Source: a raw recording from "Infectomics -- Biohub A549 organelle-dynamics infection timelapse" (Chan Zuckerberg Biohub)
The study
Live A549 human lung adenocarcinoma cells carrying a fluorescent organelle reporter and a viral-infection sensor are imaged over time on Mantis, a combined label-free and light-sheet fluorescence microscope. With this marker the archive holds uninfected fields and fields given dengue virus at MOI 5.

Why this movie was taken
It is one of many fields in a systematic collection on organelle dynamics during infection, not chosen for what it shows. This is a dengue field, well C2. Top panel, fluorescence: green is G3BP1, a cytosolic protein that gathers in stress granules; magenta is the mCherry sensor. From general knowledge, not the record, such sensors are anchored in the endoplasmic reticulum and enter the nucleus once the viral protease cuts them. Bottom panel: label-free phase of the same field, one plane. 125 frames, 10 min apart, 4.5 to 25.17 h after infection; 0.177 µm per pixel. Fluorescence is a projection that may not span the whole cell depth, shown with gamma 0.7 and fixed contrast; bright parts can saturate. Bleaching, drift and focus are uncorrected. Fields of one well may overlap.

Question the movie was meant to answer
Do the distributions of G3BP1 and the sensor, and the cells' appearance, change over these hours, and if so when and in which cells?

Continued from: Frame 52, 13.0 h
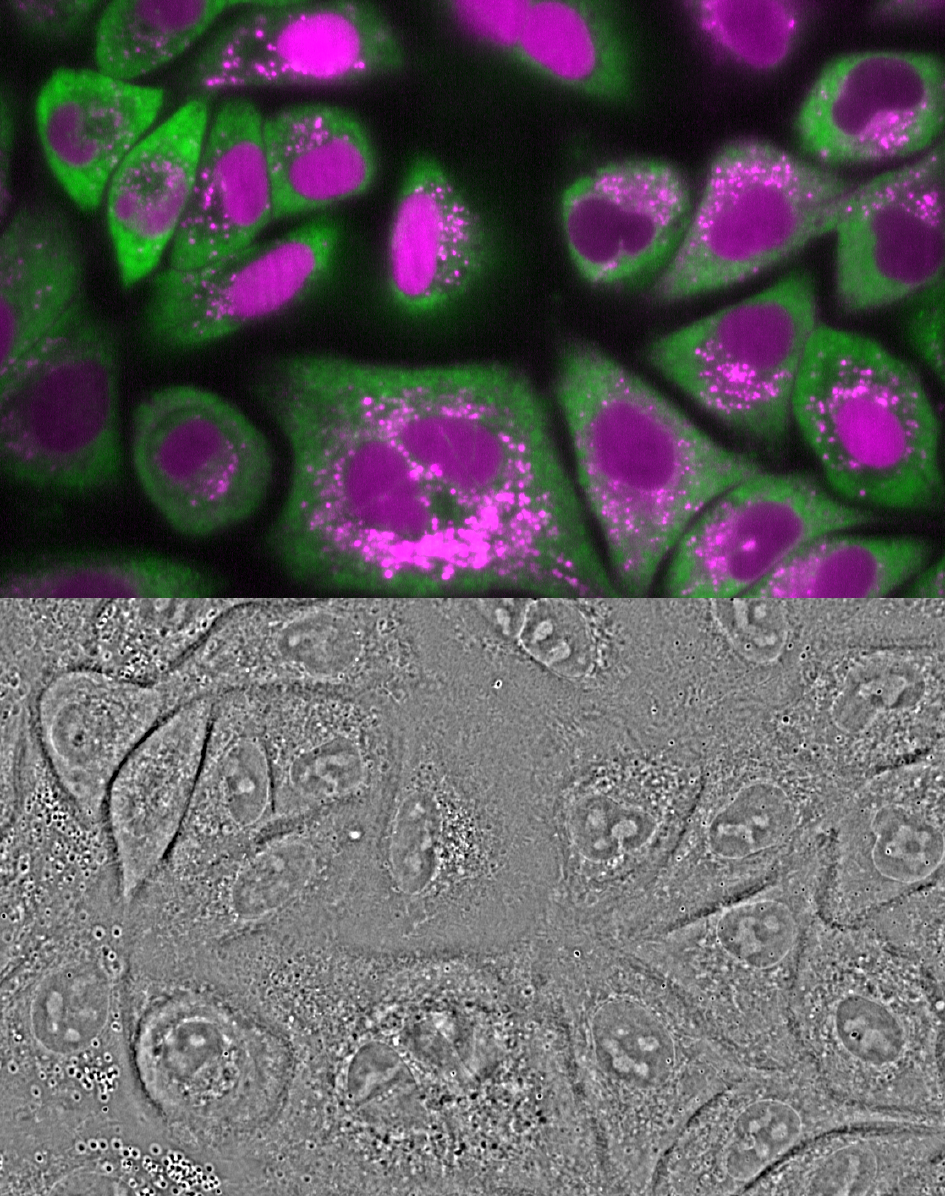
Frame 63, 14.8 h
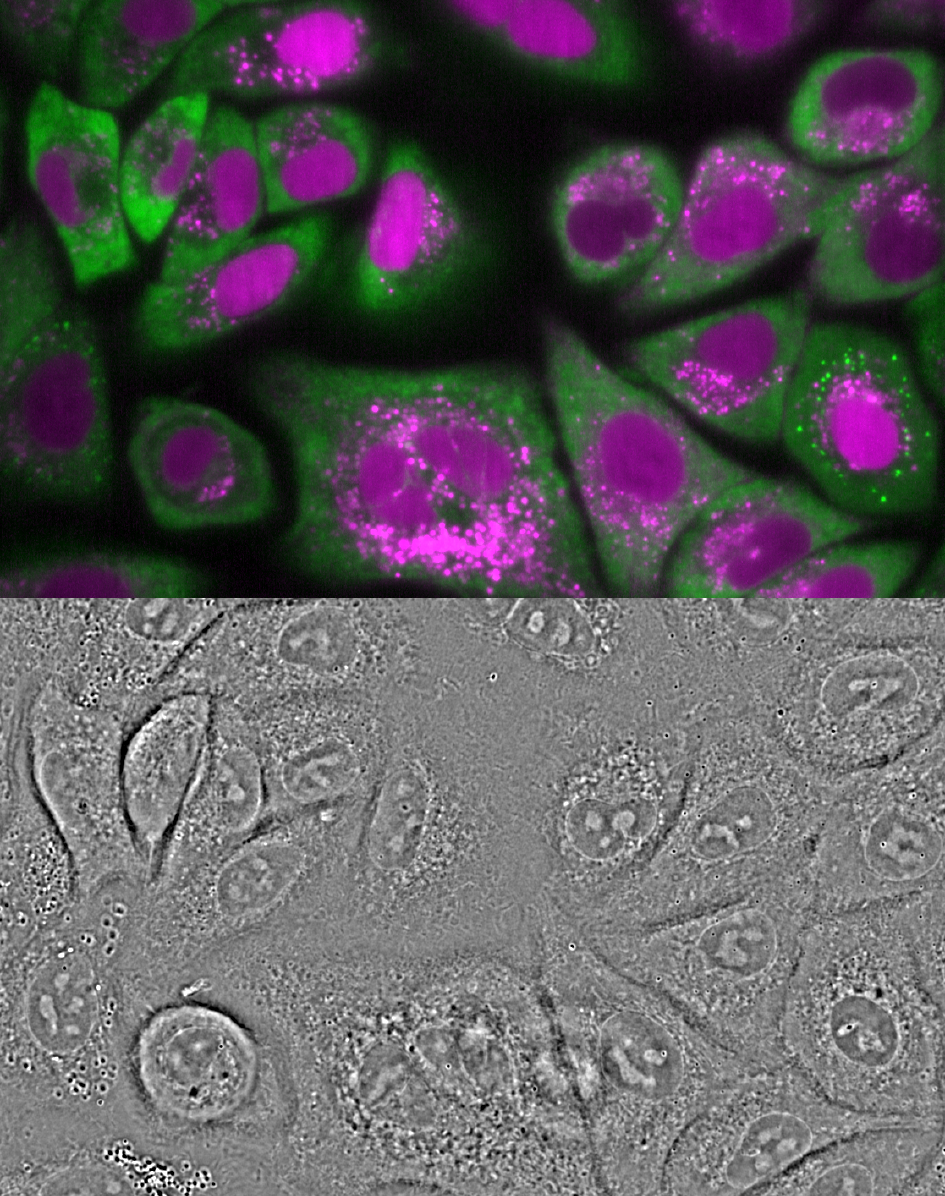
The lower-right candidate mounts the first clear stress-granule response. G3BP1 is still diffuse there at 13.8 h, begins to speckle by about 14.2 h, and by 14.8 h fills many discrete granules while the cytoplasm between them dims, so existing protein is condensing. Stalled translation is the likely cause. In dengue-infected A549 cells PKR phosphorylates eIF2α, mostly after 12 h (PMC10653888), yet in Huh7 cells dengue suppresses both eIF2α phosphorylation and granules (PMC5225315), so the trigger is not settled. The cell's mCherry-bright nucleus, intact with nucleoli, began brightening about six hours earlier without division, so protease activity preceding stress is now its best explanation, though not proven.

The left-edge cell also gains small G3BP1 granules at 14.8 h. Its nucleus remains dim, but it has risen by about half since 11.8 h and now exceeds its own weakly labelled cytoplasm, so it may simply express little sensor. Other mCherry-bright nuclei, including those of the central daughters, lack granules, which argues against stress across the whole field.

The puncta-packed cell's nuclei hold their gain, and its small neighbour rounds up further in phase without granules.

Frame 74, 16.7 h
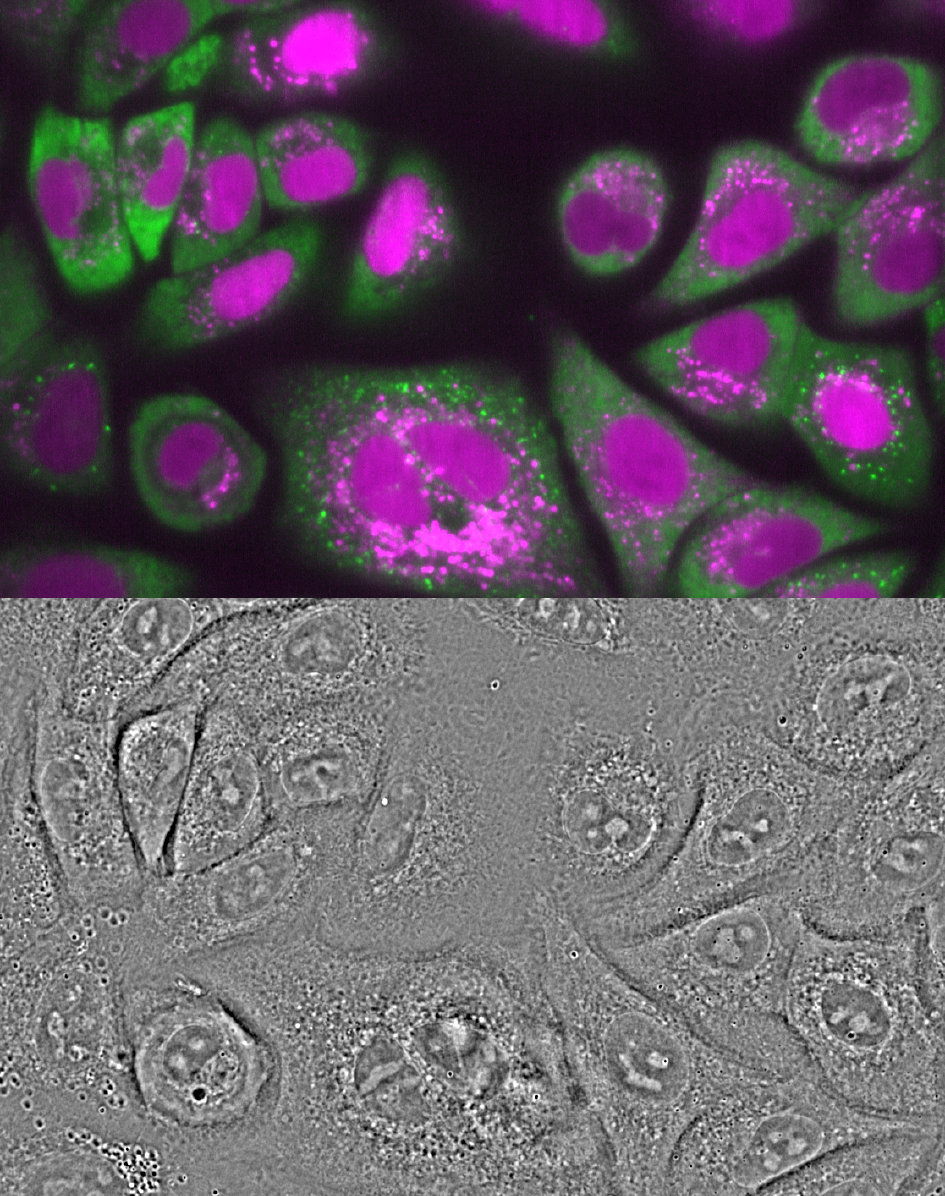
Stress granules reach more cells. The cell just right of the G3BP1-rich pair, a daughter of the 6.7 h division with an mCherry-filled nucleus, forms discrete granules at 15.0 h and keeps them, thinning, to 16.7 h; the top-edge cell gains a few small foci beside its nucleus around 15.2-16.2 h. The puncta-packed cell follows, three to four hours after its nuclei began gaining mCherry. Its G3BP1 is smooth until about 15.5 h, faintly speckled at 15.8 h and abruptly granular at 16.0 h, with granules throughout its periphery by 16.7 h. This repeats the nuclear-sensor-then-granules order of the lower-right cell and strengthens protease cleavage followed by stalled translation, perhaps through PKR. A cavity excluding both proteins lies among its sensor puncta, possibly a vacuole.

The partly visible cell at the lower-right edge, whose nucleus also carries mCherry, gains granules too. The first responder keeps its granules, while diffuse G3BP1 partly returns between them.

The spindle-shaped neighbour's nucleus brightens gradually without granules; that rise precedes a step in mCherry at 16.5 h which also occurs in uninfected fields, so gains after that step are partly instrumental. The central daughters remain granule-free, so nuclear sensor alone does not predict stress.

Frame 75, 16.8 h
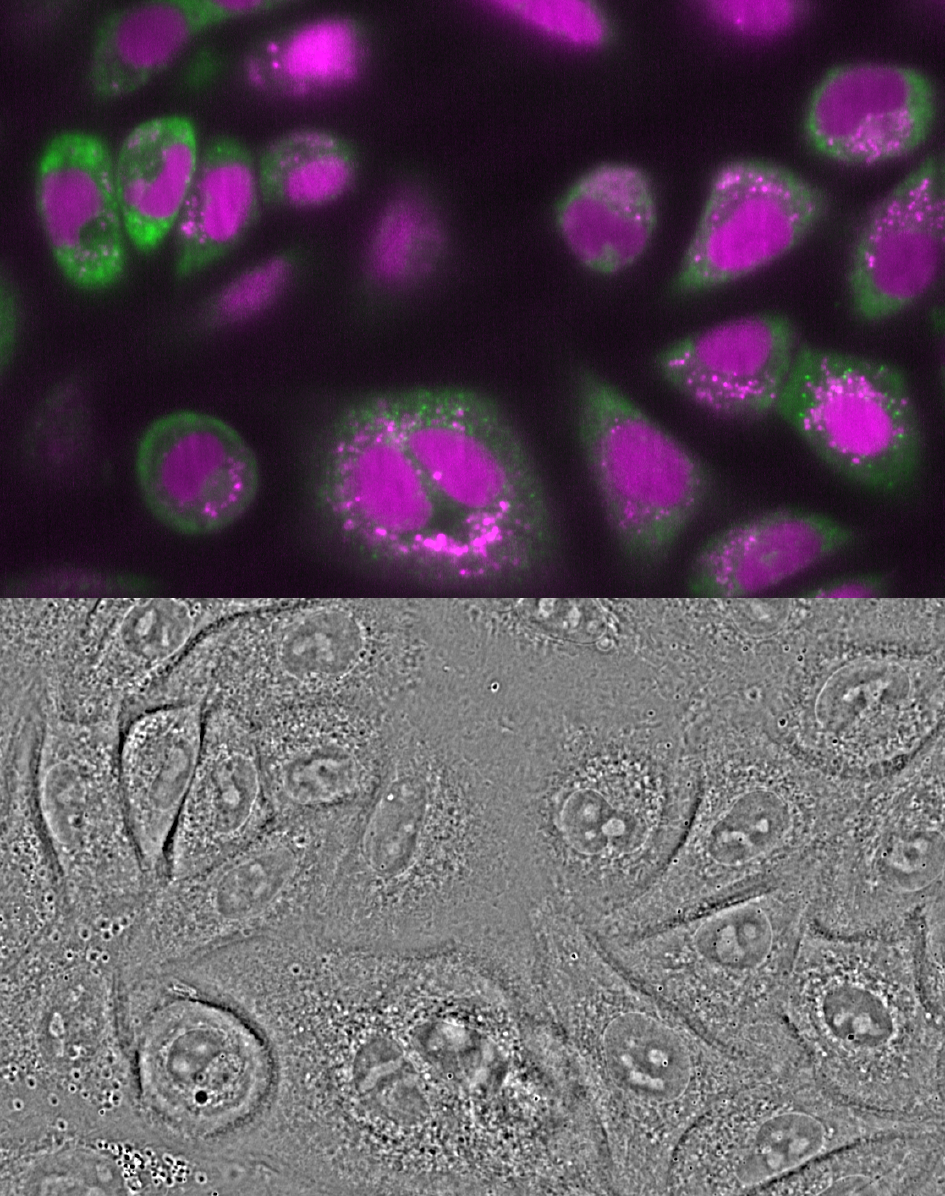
The cells probably did not change over these ten minutes; the fluorescence is now sampled at a different height, most likely higher in the cells, and uninfected fields dim in the same way at the same moment. Phase shows the same spread outlines, intact nuclei and nucleoli, yet G3BP1 and sensor dim together in flat cells. The right-hand central daughter blurs, the left-edge cell almost vanishes, and taller cells appear as smaller cross-sections. The loss of G3BP1 granules from the left-edge cell and their thinning in the puncta-packed and lower-right cells therefore cannot be read as stress granules dissolving.

The shift does reveal some depth. The puncta-packed cell loses mainly its thin, granule-rich margin, while both nuclei remain sharply filled with mCherry, making overlying ER or puncta a less likely source of that signal. Its cavity also persists at this level, supporting a vacuole with real depth. Mottled G3BP1 in the bright upper-left pair is not yet evidence of new granules. Nuclear brightness in this frame cannot be compared directly with earlier ones.

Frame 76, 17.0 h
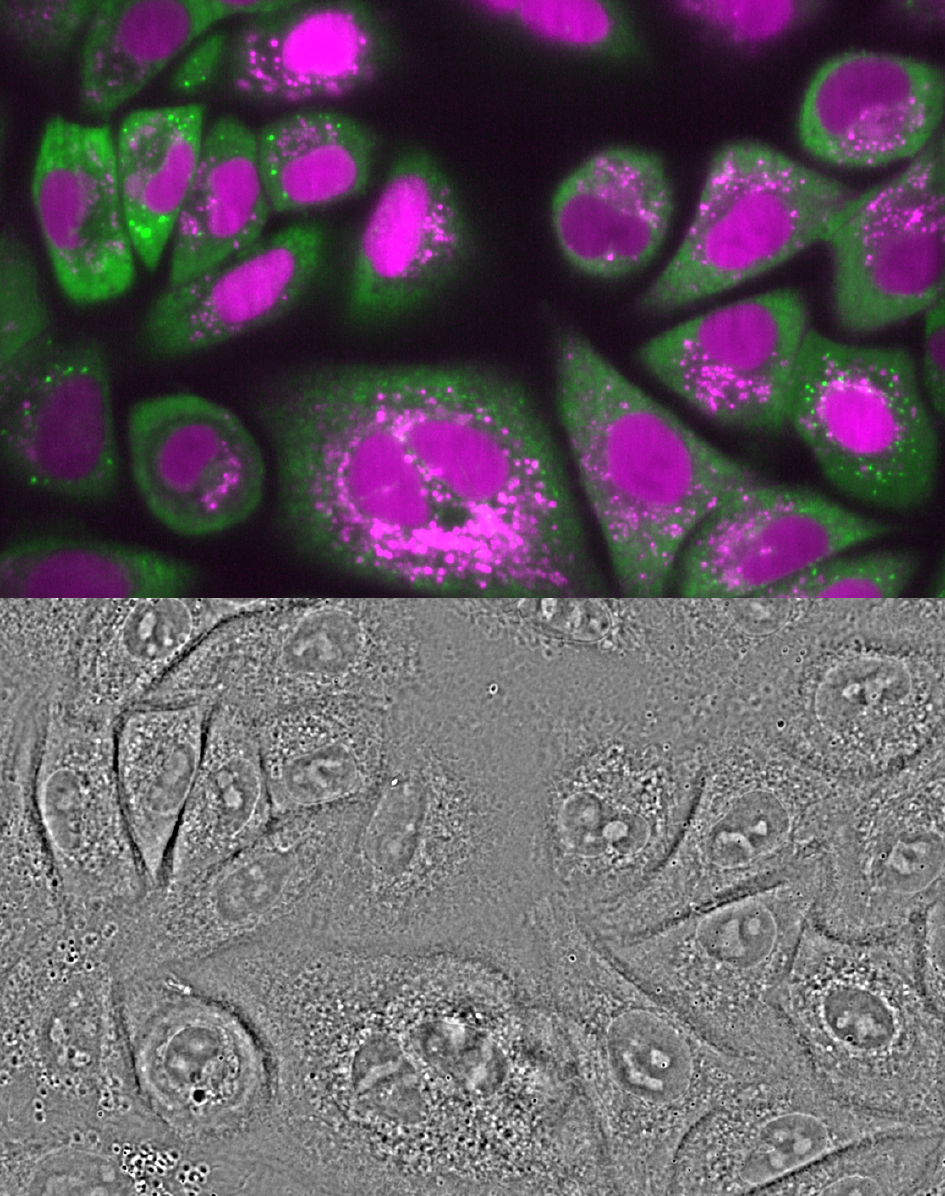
Most cells' granules outlasted the apparent loss at 16.8 h, confirming that the sampled height changed rather than the cells. Flat cytoplasm and sensor puncta return within ten minutes while phase outlines, nuclei and nucleoli stay the same. The left-edge cell again carries discrete G3BP1 granules around a dim nucleus, and the lower-right responder keeps its peripheral ones, so neither stress response had resolved.

Stress granules now also look credible in two upper-left cells. The narrower cell of the G3BP1-rich pair has bright, compact foci at both ends, and the cell two to its right has several along its margin; its nucleus holds moderate mCherry. Both lacked them at 16.7 h. The pair's other member stays mostly diffuse, so stalled translation still appears to arise cell by cell.

Two cells move the other way. The cell between them, granular since 15.0 h, is nearly smooth, and the puncta-packed cell keeps only about half its granules. Its nuclei and thin margin are back at their 16.7 h brightness, so partial dissolution is likelier than an incomplete return to height. The central daughters remain mCherry-bright and granule-free.

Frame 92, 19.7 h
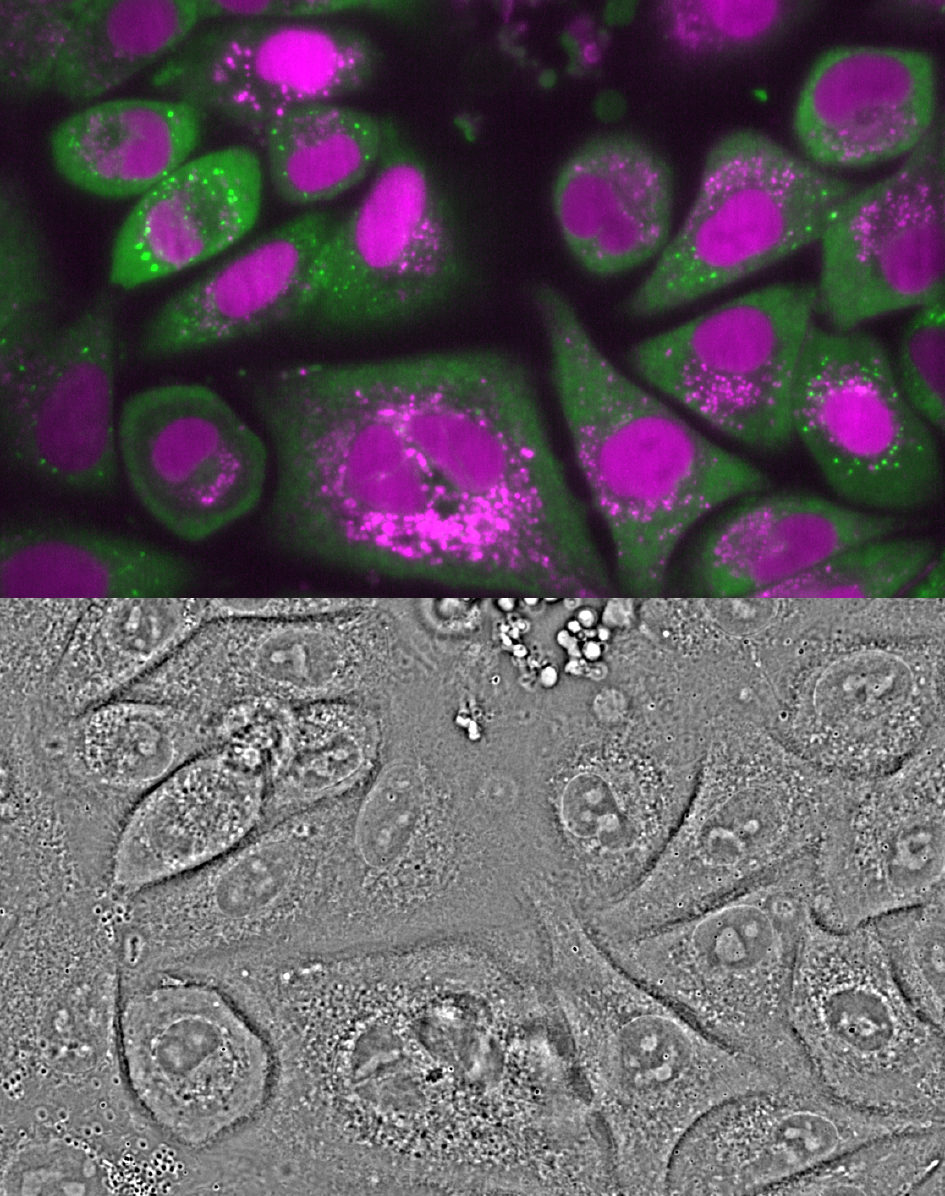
Cell death now joins the stress responses. The cell between the G3BP1-rich pair and the granule-bearing upper-left cell, which had carried granules from 15.0 h and was nearly smooth by 17.2 h, collapses by 17.3-17.5 h into a cluster of blebs. The top-edge cell, which had shown only a few small foci hours before, blebs from about 18.8 h and breaks into rounded bodies by 19.2 h. Such rapid fragmentation suggests apoptosis, possibly virus-driven.

The pair's wider member draws in and rounds as it slides beneath its sister, then condenses G3BP1 within ten minutes at 18.8 h and keeps large granules. The narrower sister instead loses its foci by 17.5 h and regains only a few. The puncta-packed cell, smooth from 17.2 h, re-forms granules from 18.7 h and loses them again by 19.5 h, so granules can dissolve and re-form within one cell.

Fine granules appear in the left-hand central daughter, mainly on the flank facing its sister, by 19.2-19.7 h, hours after its nucleus became mCherry-bright; earlier absence therefore meant delay, not resistance. The large spindle-shaped cell at upper right also gains small granules. The lower-right responder keeps its granules, while the rounded lower-left cell spreads without any.

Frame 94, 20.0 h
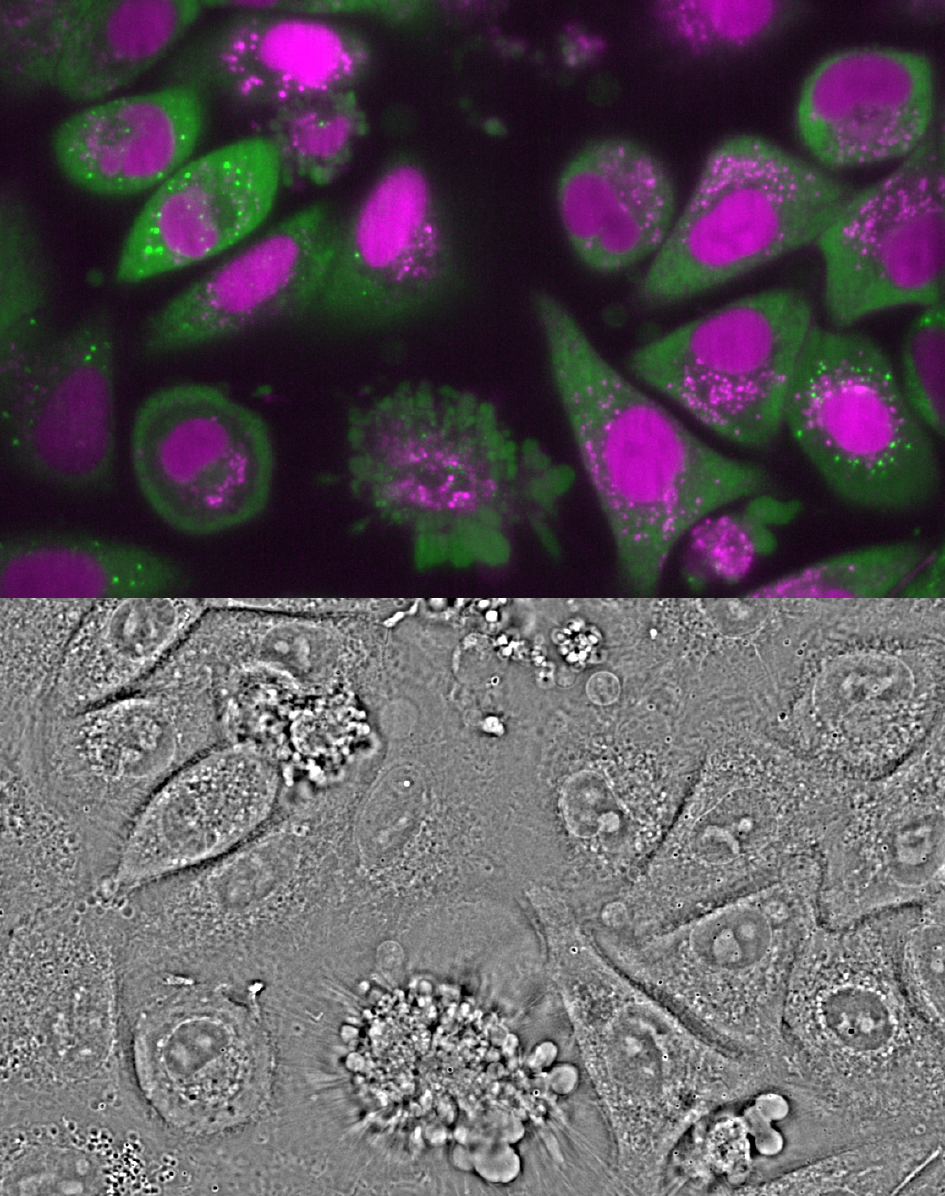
Death spreads to three more cells, suggesting apoptosis, perhaps infection-driven. The granule-bearing upper-left cell blebs by 19.8 h, sister by the 6.7 h division to the first cell to die. The puncta-packed cell, still spread then, collapses within ten minutes into a blebbing mass, leaving thin radial retraction fibres; the cell below the tapering, spindle-shaped one, speckled with G3BP1 at 17-18 h but smooth since 18.7 h, also shrinks and blebs by 20.0 h.

In apoptosis elsewhere, caspase-activated ROCK drives actomyosin contraction that pushes cytoplasm into blebs. G3BP1 filling the puncta-packed cell's blebs suggests membranes still retain protein, while sensor puncta stay central. Its two mCherry-filled nuclei are no longer distinct, so their envelopes may have failed, though rounding could have lifted them from the sampled height.

Its sequence is now nuclear sensor, granules, fading, brief re-formation, fading, then death; the upper-left cell still held granules ten minutes before it blebbed, so fading is common but not required. The lower-right responder survives with granules. Fine granules thin in the left-hand central daughter and disappear from the upper-right spindle-shaped cell, though a height change could contribute. The lower-left cell rounds as its large neighbour retracts.

